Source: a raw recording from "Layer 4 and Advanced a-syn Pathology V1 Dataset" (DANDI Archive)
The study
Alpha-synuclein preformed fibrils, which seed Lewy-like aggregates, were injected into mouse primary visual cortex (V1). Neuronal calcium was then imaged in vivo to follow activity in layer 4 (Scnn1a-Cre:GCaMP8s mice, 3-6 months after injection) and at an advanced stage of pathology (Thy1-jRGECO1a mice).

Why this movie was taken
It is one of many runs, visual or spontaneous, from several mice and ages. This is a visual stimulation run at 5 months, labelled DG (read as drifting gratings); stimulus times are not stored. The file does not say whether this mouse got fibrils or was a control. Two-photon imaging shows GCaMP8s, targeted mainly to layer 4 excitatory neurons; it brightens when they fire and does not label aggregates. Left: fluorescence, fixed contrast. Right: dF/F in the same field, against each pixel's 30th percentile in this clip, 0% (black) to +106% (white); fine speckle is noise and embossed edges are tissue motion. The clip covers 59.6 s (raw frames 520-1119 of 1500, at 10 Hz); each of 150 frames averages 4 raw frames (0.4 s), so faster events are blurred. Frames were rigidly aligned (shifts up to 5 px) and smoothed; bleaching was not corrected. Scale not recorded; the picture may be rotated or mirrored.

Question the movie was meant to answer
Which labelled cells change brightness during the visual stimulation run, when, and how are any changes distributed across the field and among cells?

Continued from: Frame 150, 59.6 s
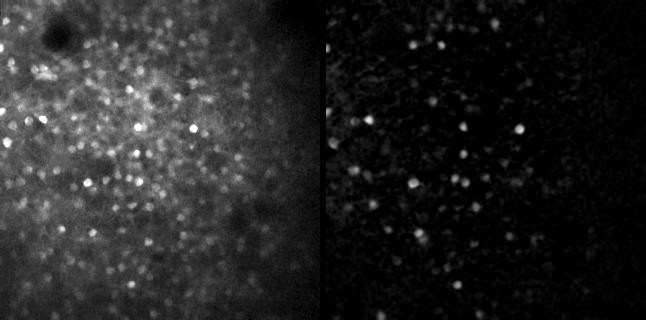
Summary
Layer 4 excitatory neurons of V1 receive thalamic input and pass it mainly to layer 2/3. Firing admits calcium, which brightens GCaMP8s. Throughout the movie, scattered neurons handed activity to others over seconds. Of 216 measured somata, about 60% rose at least once more than 20% above their surroundings, but never more than 29 together. The average number active grew from about 9 in the first ten seconds to 21 in the last, although slow focus drift could contribute. Individual neurons stayed bright for one to about ten seconds, probably through repeated spiking, and neighbours often changed in opposite directions.

The activity of the first 9 s came back in nearly the same order about 44 s later (44–53 s). The brief field-wide rises, including 8, 16.4, 32.0, 36.0, 47.2 and 55.6 s, are less secure. Silent somata and the poorly labelled side usually brightened almost as much as the neuropil, and the number of active somata mostly did not rise with them. Similar swings occur in spontaneous runs. Focus or brightness changes probably explain much of them; real neuropil activity, which can be coherent over at least 200 µm in mouse V1 layer 2/3 (PMC5519560), may add to them. The near-silences at 18 and 42 s were mostly such dips. No field-wide synchronous volley of somata or travelling wave appeared.

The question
The movie answers this partly. It shows which neurons brighten and when. At 0.0 s the active cells are mainly on the vessel side; at 23.6 s neurons near the vessel, along the same side and far from it are intense; at 32.0 s the row between vessel and centre leads; at 44–48 s the opening set returns; at 51.6 s many cells around the centre join; at 59.6 s a widely scattered set. Changes are sparse, staggered and intermixed, with near neighbours only slightly more correlated than distant cells, but the dim side cannot be judged fairly. The 44 s repeat is compatible with a repeated grating, yet without stimulus times visual responses, tuning and spontaneous firing cannot be separated. With no treatment label and invisible aggregates, nothing can be concluded about alpha-synuclein.

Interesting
1. A sequence repeats. Of 26 neurons active in the first 9.6 s, 15 fired again at 43.6–53.6 s (about 6 expected by chance), peaking in nearly the same order (rank correlation 0.93) about 44 s later. The similarity (0.30 on average at that lag) far exceeds shuffled timing (95% below 0.11), and no such repeat appears in one-minute clips of two spontaneous runs or two other grating runs. It could be a repeated stimulus or a recurring internal or running state. Confidence is high that it repeats, moderate that a stimulus drives it, since the match fades after about 9 s and was seen only once. Test it by aligning the full run to stimulus, pupil and running records.

2. Field-wide brightness swings of 15–20% are nearly proportional everywhere, and somata do not lead them. They may be focus, illumination or genuine neuropil. Confidence is high for the pattern, low for its cause. Test it with a calcium-insensitive marker, axial-motion control and unaveraged data.

3. Some neurons stay active for up to ten seconds beside neighbours with different time courses (28–30 and 49–58 s). This could reflect tuning, adaptation or altered excitability. Confidence is moderate for the pattern, low for its cause. Test it with spike inference, tuning curves, and fibril-treated versus control mice with aggregate staining.

